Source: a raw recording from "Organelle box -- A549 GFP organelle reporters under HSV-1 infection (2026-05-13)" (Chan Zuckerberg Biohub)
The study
Live A549 human lung adenocarcinoma cells, each well carrying one GFP-tagged organelle marker, were filmed uninfected or after adding mCherry-tagged herpes simplex virus 1 (HSV-1) at MOI 3. The collection allows organelles to be compared between the two conditions over time.

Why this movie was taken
It is one of 9 uninfected control fields (well D3) for the COG8 marker; 15 infected fields come from well C3. Nobody chose it for what it shows. Four panels show one field: top left, GFP-COG8 (Golgi apparatus marker), maximum projection that may miss part of the cells' depth; top right, label-free phase reconstructed from brightfield, one plane; bottom left, the virus's mCherry channel, one plane; bottom right, Hoechst (DNA), one plane. No virus was added to this well. There are 8 frames, at 0, 3, 6, 9, 12, 15, 18 and 21 h after virus was added to the infected wells; events between frames are unseen. Scale 0.352 µm per pixel. Spinning-disk confocal; fixed contrast, fluorescence at gamma 0.7, brightest parts may saturate. Bleaching, drift and focus are uncorrected. Fields of one well may overlap.

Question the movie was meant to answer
Without virus, do the COG8-marked Golgi, the cells and their nuclei change in appearance, number or position over 21 h, and if so how?

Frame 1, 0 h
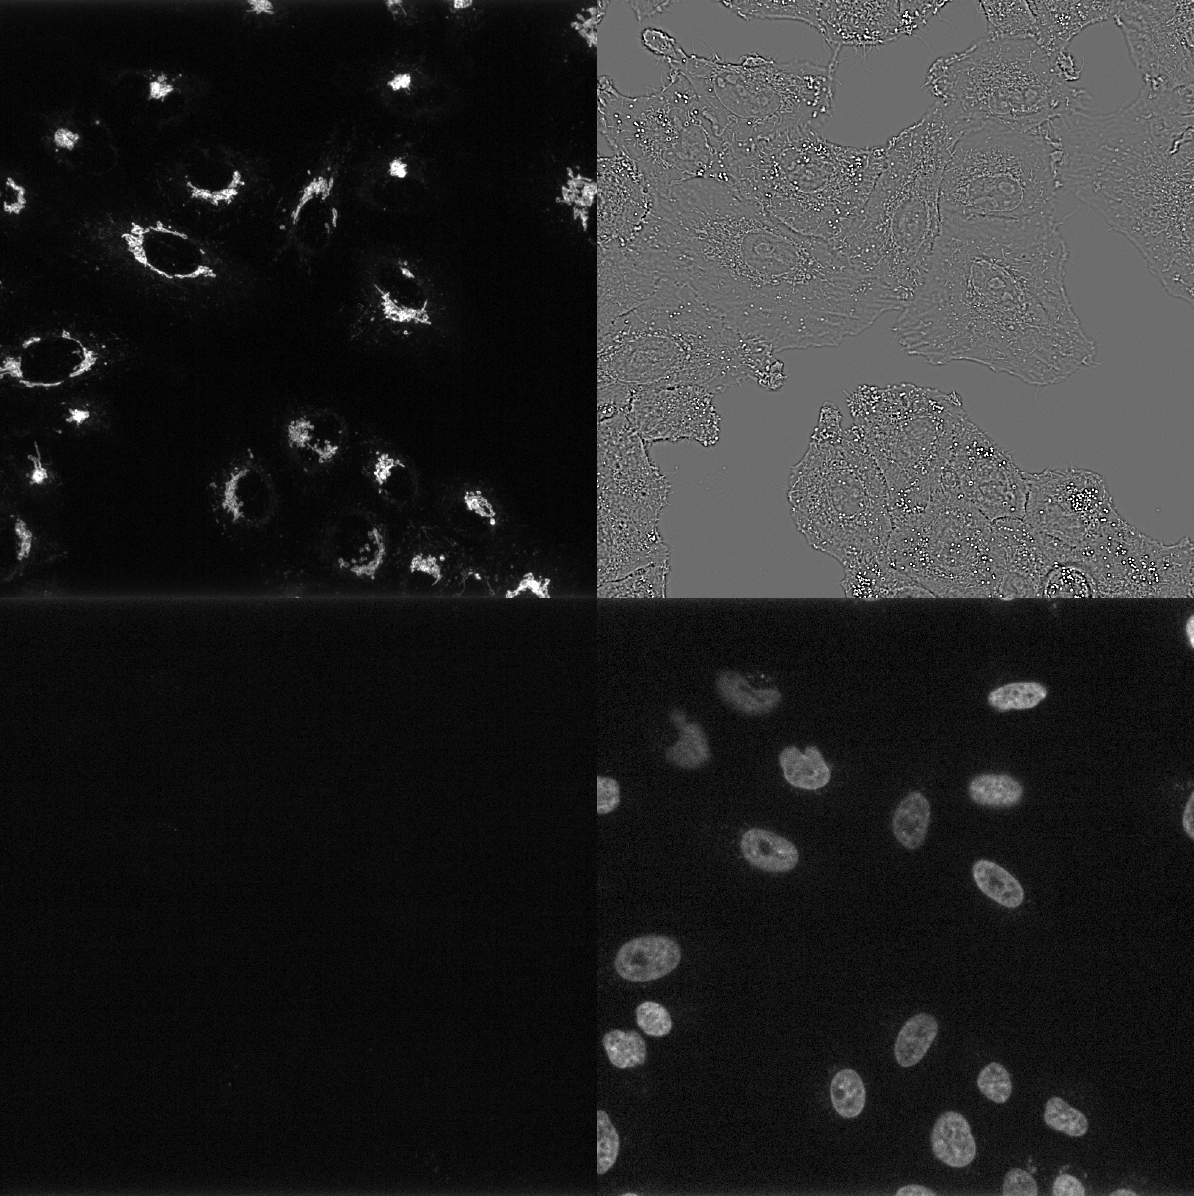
These A549 cells are a lung adenocarcinoma line, growing as flat epithelial islands with bare substrate still over about a fifth of the field, so they have room to spread, crawl and divide. COG8 belongs to the conserved oligomeric Golgi complex, which in other work tethers vesicles that return glycosylation enzymes to earlier Golgi cisternae. GFP-COG8 therefore reports where the Golgi stacks lie. Microtubules and dynein normally gather these stacks near the centrosome as a ribbon, which is dismantled at mitosis and rebuilt afterwards. HSV-1 can disperse the Golgi in other cells (PMC5572415); this virus-free well tests how much change arises from ordinary cell life, or from repeated imaging.

At the start, the Golgi is juxtanuclear in nearly every cell but varies in form. Some cells hold a compact cluster at one side of the nucleus, while others, including two with large nuclei, extend the ribbon almost around it. This probably reflects differences in cell spreading, cycle stage or COG8 level. Most nuclei are smooth ovals with Hoechst-poor nucleoli, as in interphase; a few are notched, and one indentation holds a compact Golgi. One cell at the lower edge is rounded, but the nucleus partly in view at its site has no condensed chromosomes, so it could be about to divide, just out of division and not yet spread, or detaching. The mCherry channel shows no cell-associated signal, as expected without virus.

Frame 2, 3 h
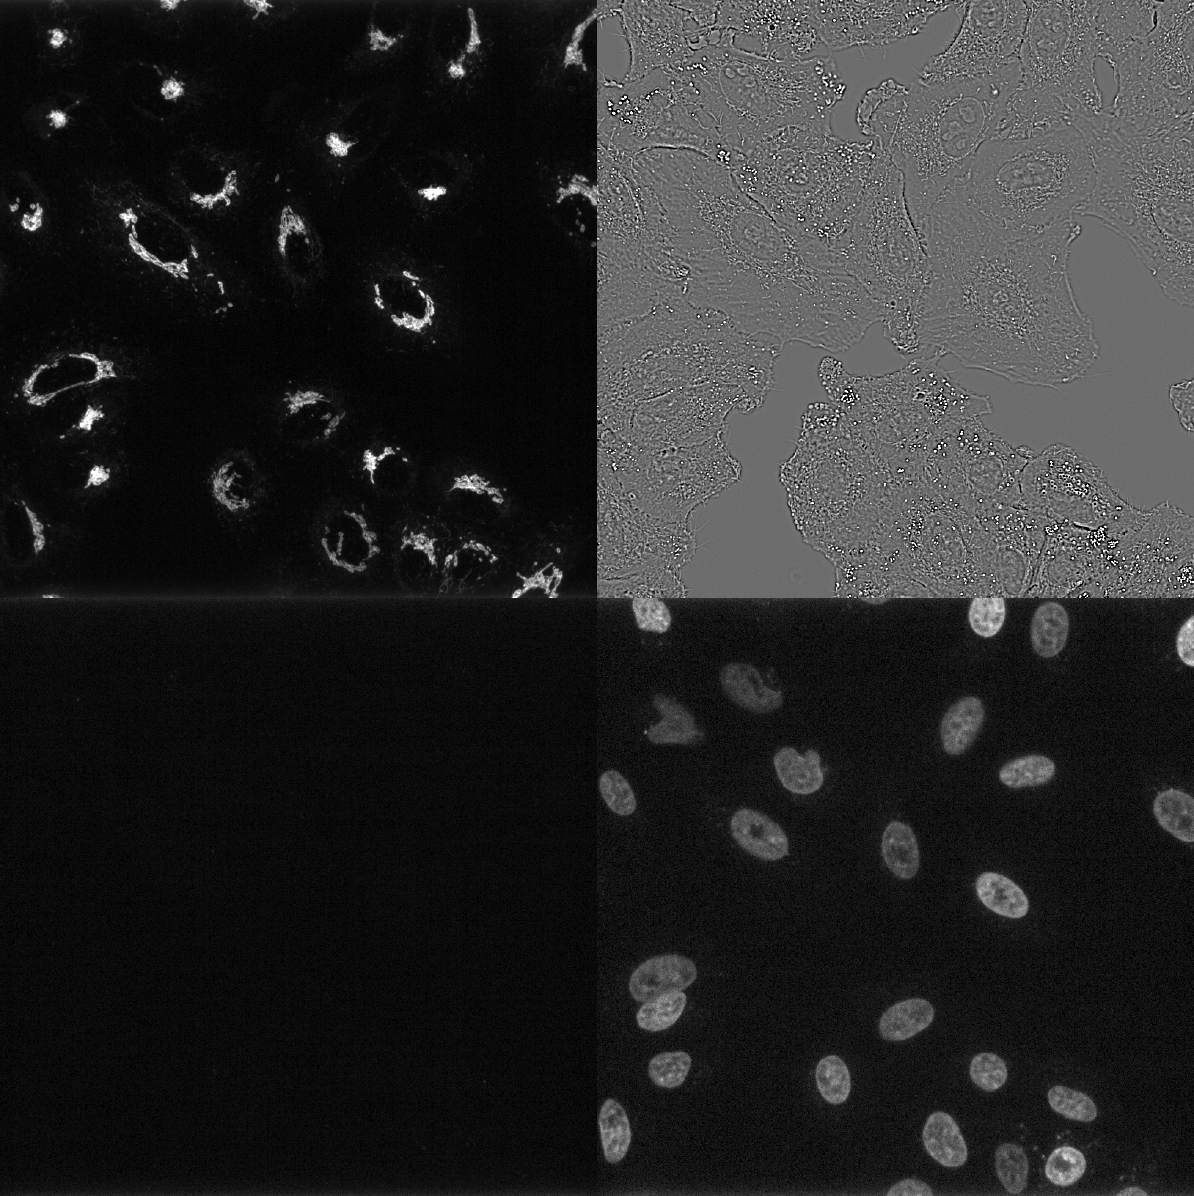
The islands are spreading and rearranging as their cells migrate. Neighbouring nuclei move in different directions, so stage drift alone cannot explain it. Upper-island cells have crept into the bare notch beside them, one now extends a narrow process toward the lower island, and the left-hand cells have advanced into the gap. Several nuclei have come into view along the upper edge; since no condensed mitotic chromosomes are visible, migration probably accounts for much of the higher count.

The Golgi travels with its nucleus but is remodelled within individual cells. In the large cell at the upper island's right margin, a one-sided ribbon now nearly encircles the nucleus, whereas another large cell has lost part of its ring. Sliding of stacks along microtubules as cells reorient could explain both. The rounded lower cell appears to have flattened, with a nucleus and Golgi ribbon now at its site; this argues against detachment, though an unseen division remains possible. The notched nuclei persist, and mCherry remains absent.

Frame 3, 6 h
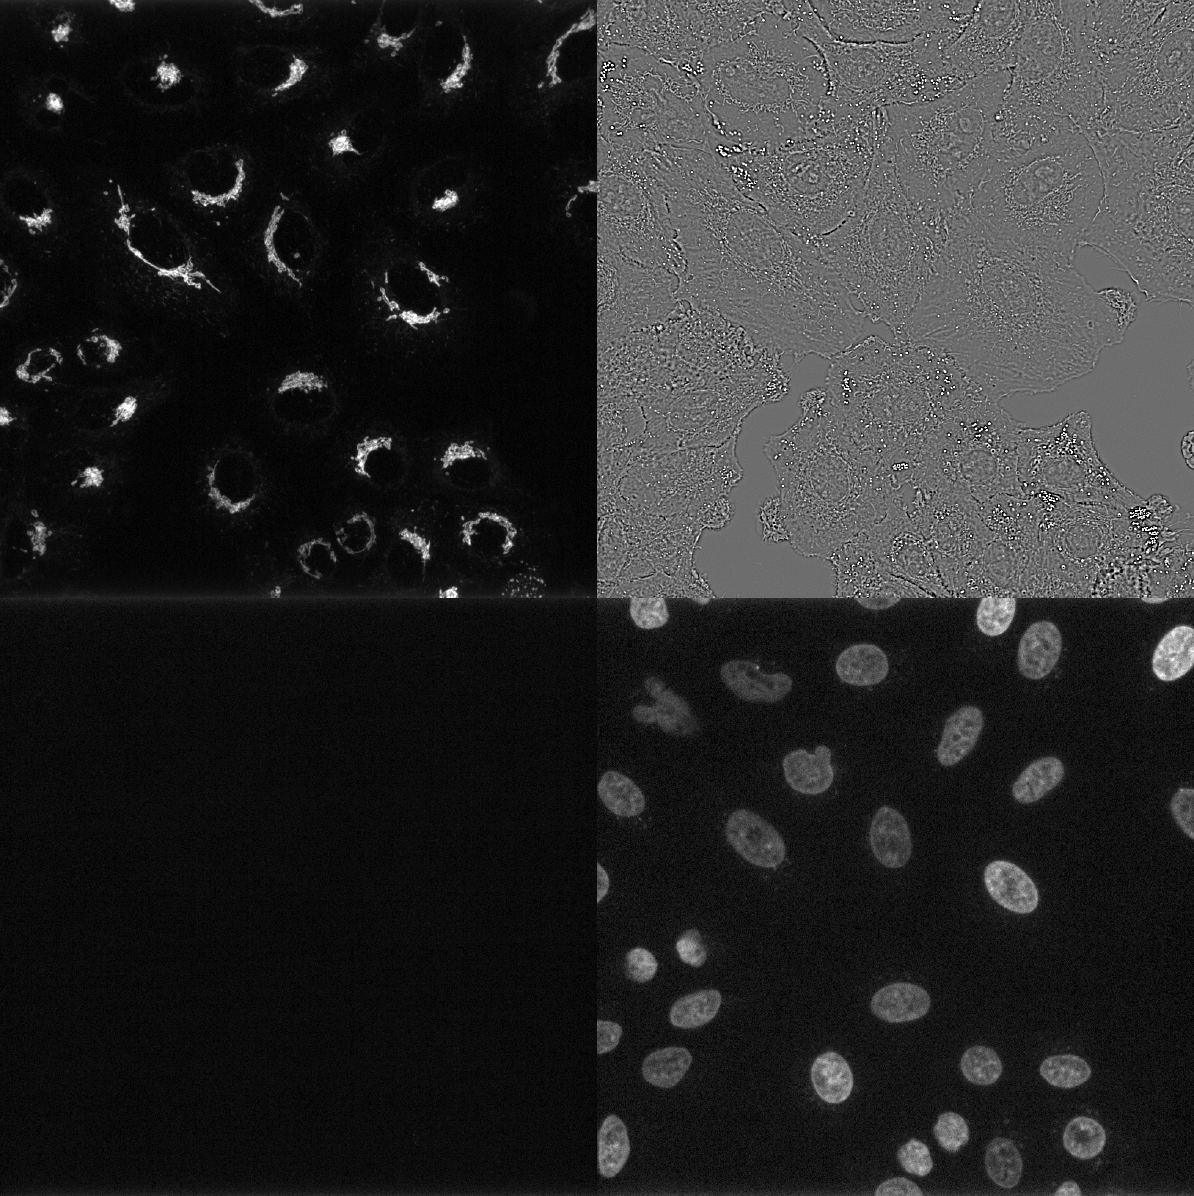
Two cells have divided since 3 h, one in the left-hand island and one in the lower island. Where each had a single larger nucleus partly encircled by Golgi, there are now two small, Hoechst-bright nuclei close together, the usual look of recently separated daughters whose chromatin is still decondensing. Each daughter already carries its own small, loose COG8 ring. The stacks were probably dispersed and shared out at mitosis, unseen here, and are reassembling around the new nuclei. At the lower right edge, scattered COG8 specks with no clear nucleus could mark another cell in mitosis, though its chromosomes may be out of plane.

Division therefore now adds to the nuclear count, alongside migration: a cell has moved in from the upper edge. The islands have narrowed the bare gap between them. Among the interphase cells, the elongated central cell's Golgi has become a one-sided crescent, while the large right-hand cell keeps its near-ring. The notched nuclei persist, and mCherry remains absent.

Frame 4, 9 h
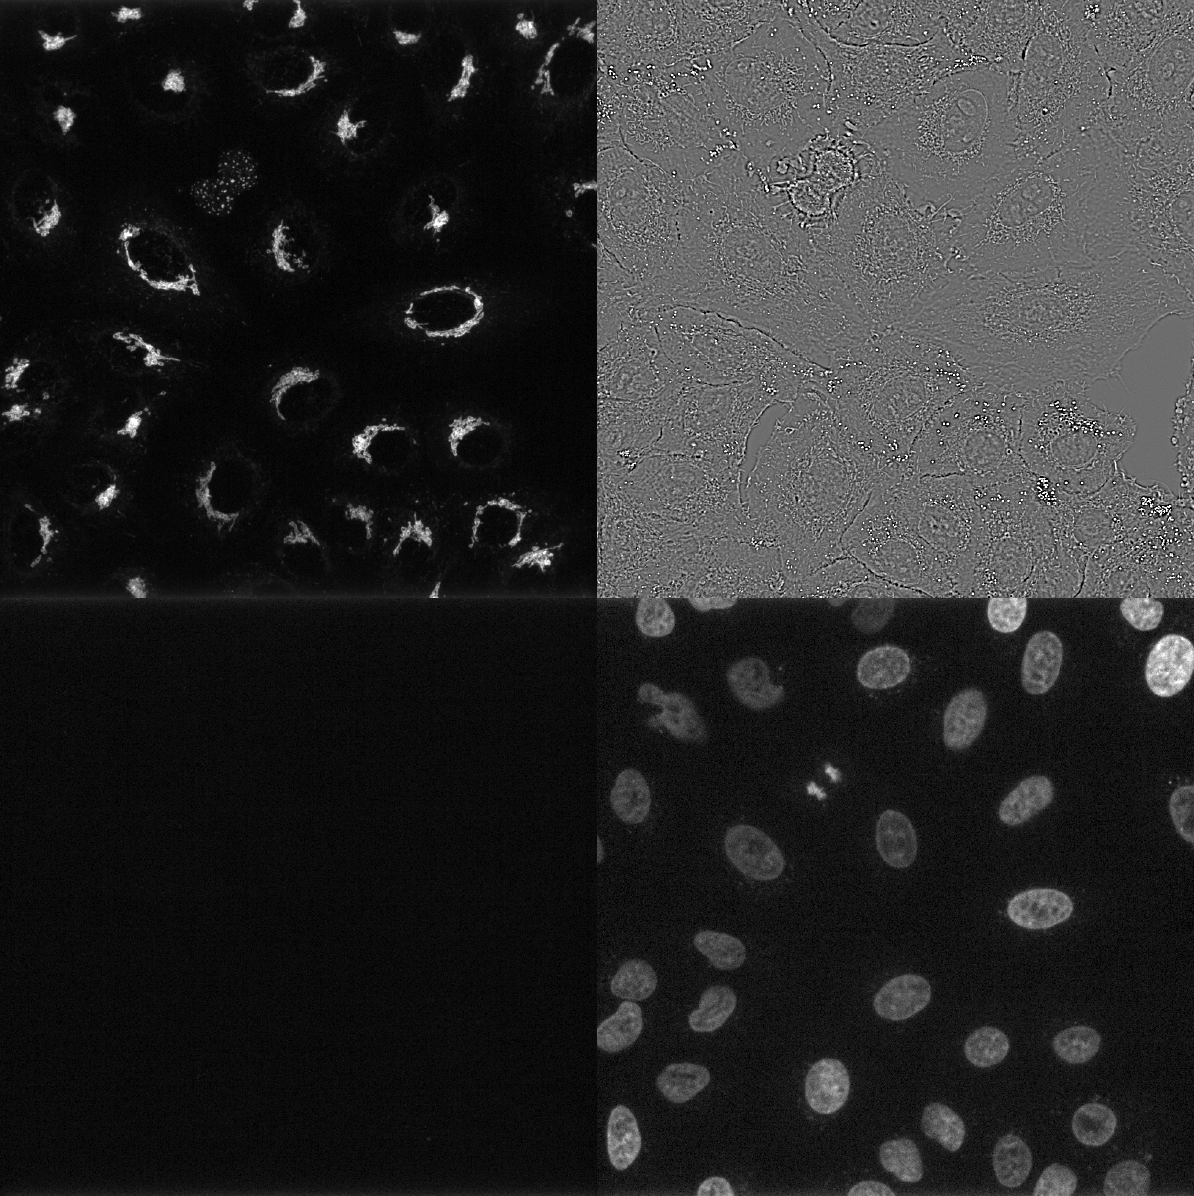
A cell in the upper island is dividing. The knob-shaped nucleus it held at 6 h has been replaced by two compact, Hoechst-bright chromosome masses, while its rounded body is already pinching into two lobes, as in late anaphase or telophase. Its COG8 crescent has become fine specks spread through both lobes. This directly shows the mitotic Golgi dispersal inferred earlier, which in other cells depends on mitotic kinases. An irregular nucleus therefore did not prevent this cell from dividing.

Rebuilding is visible in the daughters from 6 h: their nuclei have enlarged and dimmed as chromatin decondenses, and their loose COG8 rings have mostly become one-sided ribbons or clusters. At the lower right edge, a nucleus with gathered Golgi now lies where the specks were, supporting a mitosis there.

The islands have merged, leaving bare substrate mainly at the right. The large right-hand interphase cell has turned its nucleus and closed its Golgi ring. mCherry remains absent.

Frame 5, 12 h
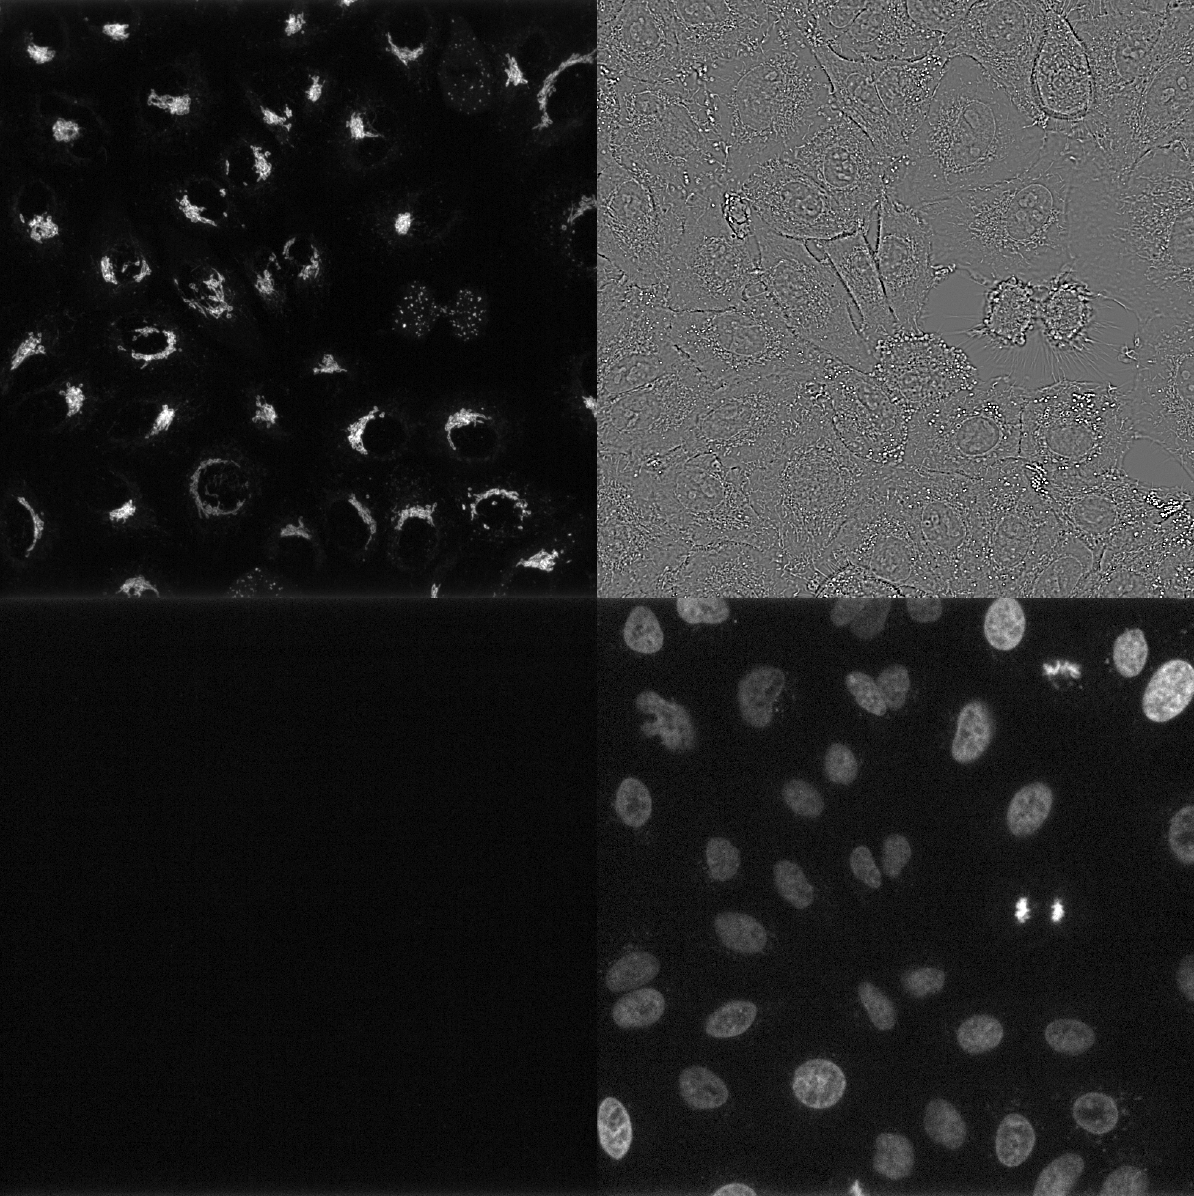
Division has surged. The large right-hand cell whose Golgi ring had closed is now in late anaphase or telophase, its chromosomes in two compact plates and its rounded body pinched into a dumbbell, with COG8 reduced to specks in both halves. Near the upper edge, another cell has entered prometaphase or metaphase, with condensed, unseparated chromosomes and its former ribbon dispersed. A rounded cell cut by the lower edge, with specks and a bright chromatin sliver, is probably a third.

The telophase cell from 9 h has become two interphase daughters with Golgi clusters beside their nuclei. Nearby, about four single nuclei have been replaced by pairs of smaller ones, so mitosis and Golgi reassembly both fit within 3 h. Several of these mothers, like the right-hand cell, had long or encircling ribbons, supporting a link with late cell cycle. The clustering suggests partial synchrony, though its cause is unknown. Rounding has reopened bare substrate beside the right-hand cell. mCherry remains absent.

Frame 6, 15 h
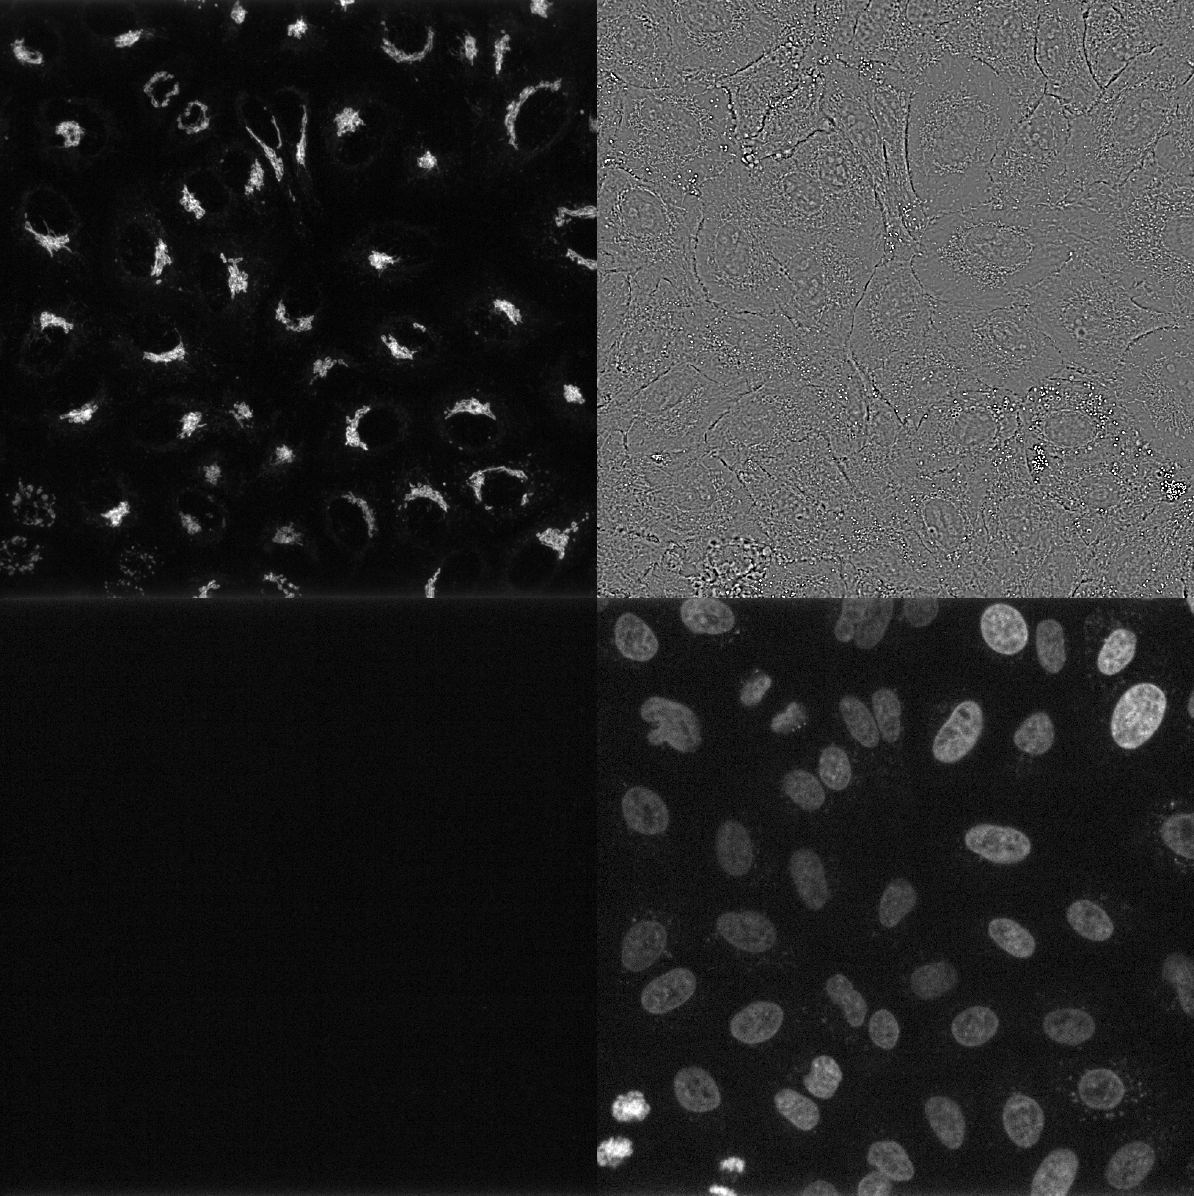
The division surge continues, and the cells that were in mitosis at 12 h have rebuilt their interphase layout. The right-hand telophase cell is now two spread daughters with smooth oval nuclei and one-sided COG8 clusters; they have re-covered the substrate exposed by rounding, and the sheet now has no bare gap left. The upper-edge mitotic cell has apparently also given two daughters, and paired nuclei at the lower edge support the third mitosis.

The lower large cell with the nearly closed ring has been replaced by two smaller nuclei, again linking encircling Golgi with approaching division; in RPE1 cells the ribbon extends around the nucleus in S phase and G2 (PMC7290758). At lower left, two cells are in late anaphase or telophase, with COG8 specks around separated, Hoechst-bright chromosomes. The upper-left daughters, from a notched nucleus, are slightly later: a boundary lies between them in phase and their nuclei are still compact and irregular, but COG8 has gathered into small rings, probably an intermediate before one-sided ribbons form.

Beside them, stacks in two narrow, elongated cells have stretched into long strands, probably along aligned microtubules. Hoechst-positive cytoplasmic specks, until now mostly few and around a few nuclei, have more than doubled since 12 h; Hoechst alone cannot identify them. mCherry remains absent.

